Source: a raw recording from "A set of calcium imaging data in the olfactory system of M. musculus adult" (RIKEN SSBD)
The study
In vivo two-photon GCaMP imaging of the adult mouse olfactory system, covering sensory neuron cell bodies, their axon terminals in glomeruli, and mitral/tufted cell dendrites and cell bodies. The collection compares activity during nasal airflow with activity during odors at several dilutions.

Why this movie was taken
It is one recording of many, of mitral/tufted cell dendrites in olfactory bulb glomeruli expressing GCaMP6f (brighter when calcium rises). The mouse is inferred to be awake, probably on a running wheel; the odor, valeraldehyde 1:200, is inferred from the file label. Both panels show the same narrow 437 x 24 µm strip (0.66 µm per pixel, enlarged 3x). Top: lightly smoothed gray fluorescence. Bottom: dF/F against the 18-22 s mean, blurred by 5 µm: black no change, red to yellow to white increasing, blue to cyan decreasing. The excerpt is 18.0-38.0 s of a 600 s recording, 0.035 s per frame (only about half the 565 frames are distinct), chosen by mean brightness. Stimulus and breathing times are unknown. Motion and bleaching are uncorrected and detector offset is not subtracted, so tissue movement can mimic signal changes.

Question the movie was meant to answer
Does calcium signal in mitral/tufted dendrites change during the recording, and if so when, where along the strip and with what time course?

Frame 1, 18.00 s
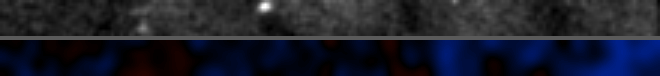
Mitral and tufted cells are the output neurons of the olfactory bulb. Each typically sends one apical dendrite into a single glomerulus, where its tuft receives glutamate from axons of sensory neurons sharing one odorant receptor. Depolarisation, back-propagating spikes and NMDA receptors bring calcium into the tuft, which GCaMP6f reports as brighter fluorescence, while periglomerular and short-axon cells restrain that drive. Because airflow also stimulates sensory neurons mechanically, tufts can follow breathing without odor. The recording asks whether valeraldehyde, an aldehyde expected to recruit only some glomeruli, adds to this activity, and where and when.

At this moment the dendrites look close to rest. Fluorescence is low and diffuse, as expected of intermingled fine tuft branches too small to resolve, and the darker gaps are probably vessels, unlabelled somata or spaces between glomeruli. One compact, very bright spot shows almost no dF/F, so it is steadily bright, perhaps a densely labelled process or cell or an autofluorescent body, rather than an active dendrite. Part of the strip beyond it sits slightly below its 18-22 s mean. Those dendrites may have lower calcium now than in the coming seconds, but noise or a small tissue shift could produce the same dip, and one frame cannot show inhibition.

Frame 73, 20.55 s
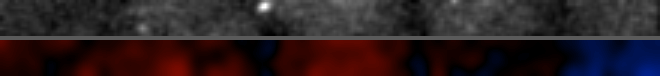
The dendrites in the end territory, beyond the last dark gap, fired a brief calcium transient and recovered, the clearest event so far. Their GCaMP6f signal was near its mean until about 20.06 s, peaked roughly 30% above it at 20.13-20.16 s across the whole patch up to the gap, and was back at baseline by about 20.34 s. Tufts sharing one glomerulus receive common sensory input, so a burst could light the whole patch together, and a fall within about 0.2 s suits GCaMP6f after a short burst. The bright spot and gaps held their places, which argues against sideways movement, though a brief focus shift remains possible.

Dendrites between the last two gaps were also slightly active, rising abruptly near 19.67 s and staying a little raised for about 0.4 s, until the end patch peaked. Elsewhere, tufts showed only small rises recurring about every 0.2 s, partly shared between territories. Mice can sniff at 2-12 Hz [PMC7378796], so this suggests breath-linked drive or breathing-linked tissue motion. A single end-patch transient cannot separate airflow, odor or spontaneous firing. The end patch's earlier dip now looks more like rest, because this transient raises the 18-22 s mean.

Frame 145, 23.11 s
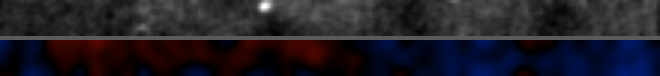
No tuft territory settles into sustained activity here; calcium fluctuates around baseline in brief, small bursts, with no clear odor response yet. The dendrites before the bright spot and those between spot and gap rise together at about 20.6 s, then more separately: those between spot and gap near 21.3 s and again around 22.9-23.0 s, those before the spot at 21.79 s. The dendrites at the opposite end of the strip from the end patch brighten around 22.6 s. The territory past the next gap stays near its mean, so the strip is not simply brightening as a whole.

Short bursts driven by single breaths could do this, since glomeruli differ in airflow sensitivity and each rise lasts only about 0.1-0.2 s. The reversals are quick even for GCaMP6f, so small breathing-linked tissue movements or noise may add to them.

The end patch produces two weaker transients at about 21.05 and 21.58 s, each less than half the size of the earlier one. Such repeated, patch-wide rises fit intermittent firing of one glomerulus better than a single focus shift.

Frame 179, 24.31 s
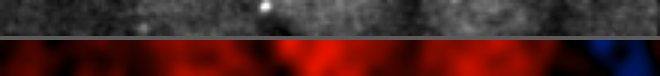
Tufts in three neighbouring territories raise their calcium together in two quick pulses, the broadest rise so far. Until 24.0 s the dendrites only flickered around baseline, apart from a small shared rise near 23.4 s. At 24.10 s GCaMP6f brightens most strongly before the spot, by about 20%, with a sharp edge that may be a glomerular border, and also past the gap beyond the bright spot. At 24.28-24.31 s a second pulse is strongest in the tufts between spot and gap and past that gap, by about 20% each, and weaker before the spot. The opposite end flickers at both times, while the end patch stays slightly low.

Shared sensory drive could do this, with glomeruli of different receptor sensitivity and local inhibition weighting each pulse differently. The pulses are about 0.2 s apart, an interval within the range of sniffing, so two successive sniffs are a likelier reading than one wave passing from territory to territory. The unequal weighting argues against a uniform focus shift, though uneven, breathing-linked tissue tilt remains possible. Whether the rise persists or repeats should help separate odor from individual breaths.

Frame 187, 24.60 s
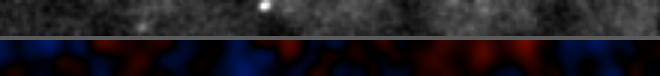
The shared rise does not last: two of the three tuft territories are back near baseline within about 0.3 s, while the dendrites past the gap beyond the bright spot decline more slowly and are almost there by 24.60 s. The tufts between spot and gap lose most of their GCaMP6f signal by 24.42 s, about 0.1 s after being strongly raised. All three territories rebound weakly at about 24.49-24.52 s and fade again.

If this is calcium, a short burst ended as sensory drive stopped and local inhibition acted, with pumps and exchangers clearing the calcium. Purified GCaMP6f needs about 0.07 s to halve at body temperature [from PMC5138832], so a fall this steep is near the indicator's limit, and noise or movement probably adds to it. The joint rebound comes about 0.2 s after the second pulse, as that pulse came after the first, so it looks like a third, weaker beat of the same rhythm, probably breathing.

The slower decline past the gap is the more credible calcium tail, perhaps from stronger or longer input there. The end patch never joins in. Nothing is sustained, so brief breath-linked events fit better than a lasting odor response.

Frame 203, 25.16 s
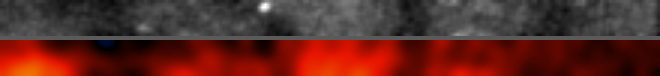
Tufts between the bright spot and the next gap abruptly raise their calcium, as do dendrites at the opposite end of the strip from the end patch, each by about 30% on average. Both territories hover near baseline or rise weakly until 25.13 s, then brighten strongly in GCaMP6f by 25.16 s, with those before the spot beginning to follow. The dendrites past the gap were already raised by 25.06 s and stay moderately so, while the end patch rises only weakly.

A strong volley of sensory input, from a deep sniff or arriving odor, could depolarise some glomeruli more than others. Within this frame the rise is mainly in the part of the strip scanned last, as expected if the onset falls during the frame, so it takes only tens of milliseconds. The still-dark gap fits territory-limited calcium, although the opposite end's dim baseline may inflate its dF/F and focus shift remains possible.

Weaker rises shared by several territories near 24.67-24.70, 24.84-24.88 and 25.02-25.06 s continue the beat of about five per second, so they suggest sniffing or breathing-linked tissue movement. This abrupt rise comes roughly when the next beat is due but far exceeds the others. It makes a deep sniff or odor onset more plausible than I last judged, but its persistence is still untested.

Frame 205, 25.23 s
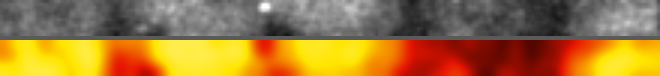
Tuft dendrites in four territories now load with calcium within about 0.07 s, to roughly 70-85% above their 18-22 s mean, far exceeding the earlier rises. By 25.20 s GCaMP6f has risen steeply at the opposite end, before the bright spot and between spot and gap. The dim stretch between the opposite end and the small structure before the spot joins just as strongly, so it probably contains sparsely labelled tufts rather than empty space. The end patch is only weakly raised at 25.20 s, but joins strongly by 25.23 s. The dendrites between the last two gaps barely change, although they took part in the earlier shared rise.

Such a steep, near-synchronous onset suits a strong sensory volley. Odor arrival is now the leading guess, though a vigorous sniff could also do this. The end patch's lag of roughly one frame could reflect lower receptor sensitivity, and the weak territory may lack matching receptors or be held down by periglomerular and short-axon inhibition. This spared territory argues against a uniform focus shift or a general rise in brightness. The modest rise in the darker gaps is probably out-of-focus neuropil and blur. Persistence remains the test.

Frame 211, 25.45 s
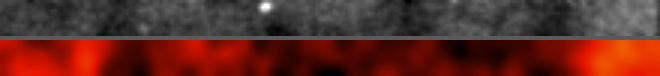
The sensory volley ends and the tufts clear their calcium, each territory on its own schedule. The dendrites between the bright spot and the next gap fade first, nearing baseline by 25.45 s. Those before the spot, the dim stretch beside them and the opposite end stay modestly raised. The end patch keeps rising until about 25.30 s, when it almost doubles its baseline, then declines and remains the most active. The territory between the last two gaps never joins, and its slight rise mostly fades by about 25.38 s.

The falls are smooth but fast, with half-times of about 0.06-0.09 s. That is close to the roughly 0.07 s that purified GCaMP6f needs at body temperature [from PMC5138832], so sensory firing must have stopped abruptly, with calcium extruded quickly and local inhibition probably curbing further spikes; some tissue movement could also contribute. The staggered peaks make calcium more convincing than a uniform focus shift. The end patch's peak lag is nearer two frames than one, perhaps from weaker or later receptor drive.

Persistence was too strict a test: odor responses can also fall between sniffs, so repetition on later breaths is the better one. One volley cannot separate odor from airflow.

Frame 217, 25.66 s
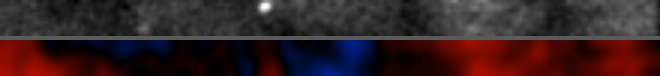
The tuft territories now part ways: as the shared volley wanes, dendrites between the bright spot and the next gap drop about 5% below their 18-22 s mean, while those between the last two gaps rise modestly. Both changes are present by 25.55 s and last through 25.66 s, so they outlive single-frame flicker. The low territory may have lost ongoing breath-linked drive, perhaps because periglomerular and short-axon cells recruited by the volley now inhibit it. The late rise suggests slower or weaker input, or release from inhibition, so my earlier "never joins" was premature.

Dendrites before the spot settle around baseline, whereas the opposite end keeps a modest tail of about 15-20%, as expected if continuing input persists there: residual calcium from the volley should mostly be gone. The end patch's GCaMP6f signal keeps falling, with one steeper step near 25.52 s, and levels off about 10% above its mean instead of returning to it. Opposite changes in neighbouring territories argue against uniform dimming, but tissue tilt could mimic them.

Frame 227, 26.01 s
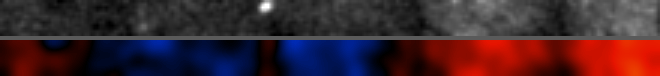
The tuft territories now split into two groups: dendrites between the last two gaps and in the end patch build up calcium, while those on both sides of the bright spot sit at or below their 18-22 s mean. Between the gaps, GCaMP6f climbs until about 25.84 s and then roughly holds. The end patch rises by 25.77 s, dips, then is strongest at 25.94-26.01 s. This slower, maintained rise differs from the brief volley and suits continuing sensory input, perhaps odor acting on matching receptors.

Dendrites between spot and gap stay low throughout, and those before the spot follow by 25.94-26.01 s. Short-axon and periglomerular cells could be inhibiting them, but lost breath-linked drive would look the same. The opposite end rises again at 25.73-25.77 s and fades almost to baseline, probably a smaller breath response.

The territory spared by the volley is now among the most active, so lacking matching receptors is a less likely explanation. Slow tissue tilt could still produce part of this split.

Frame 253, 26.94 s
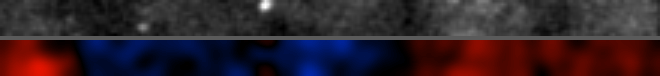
Tufts in three territories hold raised calcium for most of a second, while those on both sides of the bright spot stay at or below their 18-22 s mean. Between the last two gaps, GCaMP6f stays high until about 26.65 s and then weakens. The end patch adds a stronger burst near 26.3 s, falls by 26.72 s, rises again to nearly 30% around 26.83 s and is close to baseline by 26.94 s. The opposite end recovers from its brief dip within about 0.1 s and then stays modestly raised, so its earlier rise was not simply a small breath response that ended. The dim stretch beside it, which joined the volley, is back at baseline, so it probably belongs to a separate glomerulus.

This activity outlasts GCaMP6f decay after one burst, so it suggests continuing sensory input, perhaps odor, with individual sniffs adding peaks such as the end patch's. The low tufts may be inhibited by periglomerular and short-axon cells, or simply less driven than during 18-22 s. In other awake mice, odors excite some mitral/tufted glomeruli while suppressing others in the same field [PMC11908152].

The bright spot starts to slide slowly across the strip's width, so slow displacement or tilt may bias these levels, though it poorly explains the end patch's quick separate bursts.

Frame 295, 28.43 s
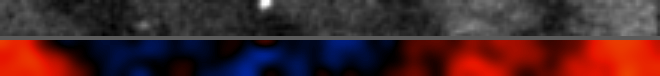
Tufts in the same three territories stay calcium-loaded for another 1.5 s, and those on both sides of the bright spot stay at or slightly below their 18-22 s mean. This split has now lasted almost 3 s, far longer than GCaMP6f decay after one burst, so it strengthens the case for continuing, glomerulus-selective input, probably odor. The low tufts do not deepen steadily, as ongoing inhibition or simply less drive than during 18-22 s would both allow.

The active territories pulse rather than hold a flat level. The end patch stays within about 10% of baseline through most of 27.0-27.5 s, rises by about 20% near 27.6-27.7 s, eases and is strongest at 28.43 s. Dendrites between the last two gaps stay about 15-25% raised, with a peak of about 30% near 27.8 s, and the opposite end climbs slowly from under 20% to about 30%. The end and between-gaps rises partly coincide, so tufts of these glomeruli probably share some sniff-driven input but differ in how strongly each sniff engages them.

The bright spot slides about 1 µm across the strip over these seconds. Slow displacement may therefore bias the sustained levels, especially the slow climb, but is a poor cause for pulses that differ between territories.

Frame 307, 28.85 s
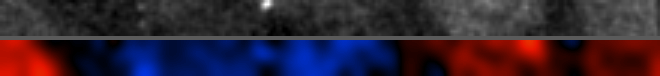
Calcium-loaded tufts keep their drive until about 28.71 s, the opposite end peaking near 40% at 28.67 s, then GCaMP6f drops along nearly the whole strip by 28.85 s. The end patch falls most, to about 10% above its mean, while dendrites between the last two gaps and at the opposite end roughly halve but stay raised. The already low tufts on both sides of the bright spot sink further.

A shared pause in sensory drive between sniffs could do this, with calcium clearing in the active tufts and the low ones losing residual breath-linked input. But the small structure before the spot nearly vanishes over the same frames, and the bright spot, which should not follow activity, dims too. A brief tissue or focus shift is therefore probably a main cause of the strip-wide fall, including the deeper dip in the low tufts.

Before the drop, the end and between-gaps tufts and the opposite end are all high together at 28.67-28.71 s. That common peak fits shared sniff-driven input. The split between active and low territories itself persists, still favouring glomerulus-selective input.

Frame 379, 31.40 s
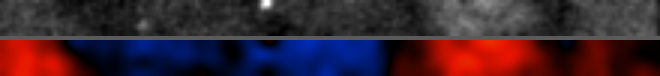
The active tufts no longer behave as one group. The strip-wide fall bottoms out near 28.95 s and largely reverses by 29.15 s as the bright spot and small structure also recover, which fits a brief tissue shift. Dendrites at the opposite end then keep their calcium high, climbing from about 20% to 25-35% above baseline by 30.2-30.9 s, while the end patch sinks below its 18-22 s mean between about 29.7 and 30.1 s and recovers only weakly. Between the last two gaps, GCaMP6f sinks almost to baseline at 29.70 s, stays modestly raised, then brightens across the whole territory at 31.40 s. Lasting input, probably odor, could hold the opposite end up, while the end patch may be losing drive through receptor adaptation or local inhibition. The new between-gaps rise could be a fresh sniff-driven burst.

Tufts around the spot now sit lower than before the shift: those before the spot about 10-12% below their mean instead of about 4%, and those beyond it about 12-14% instead of about 9%. They recover slightly by 31 s rather than sinking on, which argues against progressive bleaching. Stronger inhibition or further loss of drive could explain this step, but it follows the tissue shift, and the spot has also moved partly out of the strip, so a small lasting displacement is an equally good explanation.

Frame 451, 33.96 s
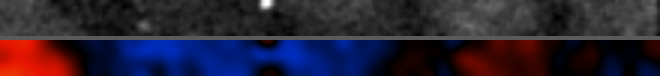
Tufts at the opposite end stay calcium-loaded while the other active territories drop to baseline and burst again. The opposite end's GCaMP6f eases slightly at 31.83 s, is highest, about 35%, at 32.26-32.68 s and remains strong at 33.96 s. That fits continuing, probably odor-evoked, input to its glomerulus, although slow tissue displacement could also help hold it up.

Between the last two gaps, the 31.40 s rise is gone by 31.83 s. A second burst of similar size, reaching almost 30% at 33.11 s, lasts longer: it stays above 15% until about 33.74 s and falls to near baseline by 33.85 s. The end patch joins modestly at 33.11 s, builds from about 33.3 s to a peak near 27% at 33.53 s and is near baseline by 33.85 s. A deeper sniff or short series of sniffs could drive both, with the end patch responding later or being recruited separately. Its strong burst weakens my suggestion that adaptation was removing its drive.

Tufts around the spot stay low, with small lifts during this burst and dips near 31.83 and 33.85 s. The small structure fades around 33.1-33.3 s, so a tissue shift overlaps the start of the burst; but the end patch peaks after the structure has recovered, which favours calcium there.

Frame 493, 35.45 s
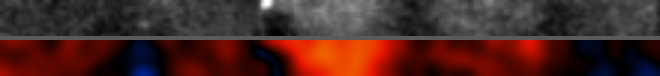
Tufts between the bright spot and the next gap break out of almost 10 s of low signal with a strong calcium burst, just after the opposite end loses most of its sustained activity. The opposite end's GCaMP6f peaks above 40% at about 34.77 s, falls from then on, and is only about 5% above its mean at 35.23-35.27 s. The low tufts regain their mean by 35.30 s, then brighten across their whole territory to nearly 40% by 35.45 s, while those before the spot and the dim stretch near the opposite end rise weakly above their means.

This order suggests that odor-driven input, and any lateral inhibition it recruited, is ending, so a sniff can again excite the quiet glomeruli. A new deep sniff alone would also fit. The burst shows that these dendrites remained excitable, so bleaching or lost focus is an unlikely cause of their whole long low period. Between the last two gaps, activity is near baseline at first and rises modestly around 35.0 s, and the end patch hovers near baseline.

The small structure and the spot dim briefly at about 34.8-34.95 s, so a tissue shift may exaggerate the first part of the opposite end's fall. They have recovered to near their recent levels before the burst, and the dark area beside the spot stays dark, so the burst is better explained by territory-limited calcium. Its persistence is untested.

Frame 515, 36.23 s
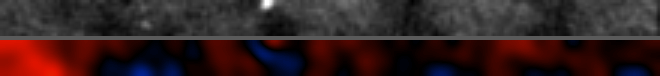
The tufts between the bright spot and the next gap end their burst and clear most of their calcium, while those at the opposite end build theirs up again. The burst peaks just above 40% at 35.52 s, eases to 25-30% at 35.62-35.73 s, is near baseline by 35.84 s and rebounds weakly around 36.0-36.1 s, perhaps on a smaller sniff. The overall fall, halving in about 0.2 s with a shoulder, suits GCaMP6f decay with a little further input.

Dendrites before the spot peak later and lower, about 20% at 35.6 s, and stay modestly raised until about 36.09 s; the dim stretch beyond the small structure also rises, most at about 36.0 s. So several territories that fired in the earlier volley and then stayed near or below baseline become active again together, as expected if a shared suppression or loss of drive has eased.

The opposite end climbs gradually from its low near 35.25 s to 25-28% at 36.1-36.23 s, so my suggestion that odor-driven input was ending looks premature. Between the last gaps activity stays modest, with small peaks at 35.52 and 36.01 s; the end patch stays close to its mean.

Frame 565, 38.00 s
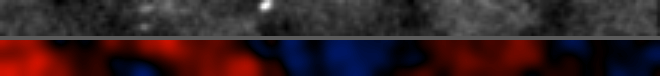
Tufts at the opposite end regain high calcium, peaking near 33% at about 36.5 s, then ease to roughly 20% and hold that level for the rest of the excerpt. Renewed, probably odor-evoked, input would explain this, so the drop near 35.2 s looks more like an interruption than the end of a response, although the level now is lower than before that drop.

Dendrites before the bright spot rise to 15-20% at about 36.9-37.26 s, are nearly back at baseline at 37.40 s and burst again to about 25% near 37.9 s, perhaps on separate sniffs. Tufts between spot and gap and those between the last two gaps rise together to 20-25% near 37.26 s. Both then decline below their means near 37.8 s; only those between the last gaps recover by 38.00 s, so the spot-to-gap tufts' release from low activity may be temporary. The end patch mostly stays near or slightly below its mean.

Paired rises and falls now flank the bright spot and the small structure, showing a displacement of about 1 µm since 18-22 s. This may bias sustained levels, but uniform drift poorly explains territories changing in different directions. Without breathing and odor times, the cause remains unproven.

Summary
Each glomerulus passes input from sensory neurons sharing one receptor to mitral/tufted tufts, while periglomerular and short-axon cells restrain it. GCaMP6f reports the resulting dendritic calcium.

Until about 24 s the tufts fluctuated around baseline, with small rises about five times per second, probably breath-linked, and brief bursts such as the end patch's at 20.13-20.16 s. Three territories rose together in two pulses at 24.10 and 24.28-24.31 s and had largely faded by 24.60 s. A much stronger volley at 25.16-25.30 s raised four territories and a dim stretch near the opposite end by about 70-95%, probably through a sniff or arriving odor, but spared the dendrites between the last two gaps.

From about 25.5 s the tufts diverged. Those between the last two gaps, in the end patch and at the opposite end were active for seconds, while those around the bright spot stayed at or below their 18-22 s mean for almost 10 s. After about 29 s the opposite end held high calcium, whereas the other active territories burst intermittently. The opposite end lost most of its signal between 34.8 and 35.25 s, and the quiet spot-to-gap tufts then burst, peaking at 35.52 s. By 38.00 s the opposite end was again raised, dendrites before the spot were active, and those just beyond it were low.

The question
Yes for GCaMP6f signal, with some doubt about how much is calcium. Its timing differs along the strip: little at 18.00 s, brief pulses fading by 24.60 s, a volley that rose in under 0.1 s and fell with half-times of about 0.06-0.09 s, then seconds-long opposite changes in neighbouring territories, as at 26.01 and 31.40 s. Different territories moving in different directions makes calcium the likely main source. However, the fastest falls are at the limit of the indicator, the tissue shifted briefly near 28.95, 33.2 and 34.85 s, and it slid about 1 µm between about 26.3 and 28.5 s, so amplitudes and slow levels are uncertain. The roughly 10 s between the volley and the 35.2-35.5 s reversal would suit an odor pulse of fixed length, but without odor and breathing times that is a guess.

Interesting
1. The tufts on both sides of the spot joined the volley, then stayed low until about 35.3 s while other territories were active. Lateral inhibition could hold them down, as could lost breath-linked drive or displacement; odors are known to excite some mitral/tufted glomeruli and suppress others in one field in awake mice [PMC11908152]. The low signal is fairly certain, although part of its deepening after 28.9 s may be displacement; inhibition is not certain. Silencing short-axon cells, with a calcium-insensitive reference dye for movement, would test it.

2. The opposite end sustained its calcium while the between-gaps tufts and end patch burst intermittently. Their glomeruli may differ in receptor affinity, adaptation or sniff coupling. I am moderately sure of the different time courses. Repeated odor trials with sniff recording and imaging of sensory terminals would separate input from local circuitry.

3. The quiet tufts' burst from about 35.3 s followed the opposite end's fall, and the territory before the spot and the dim stretch also became active. This could mean release from inhibition. Confidence is low: it happened once, a tissue shift overlapped the start of the fall, and when the opposite end recovered by 36.23 s the quiet tufts did not return to their long low state. Trial-by-trial correlation, then optogenetic suppression of one glomerulus, would test it.

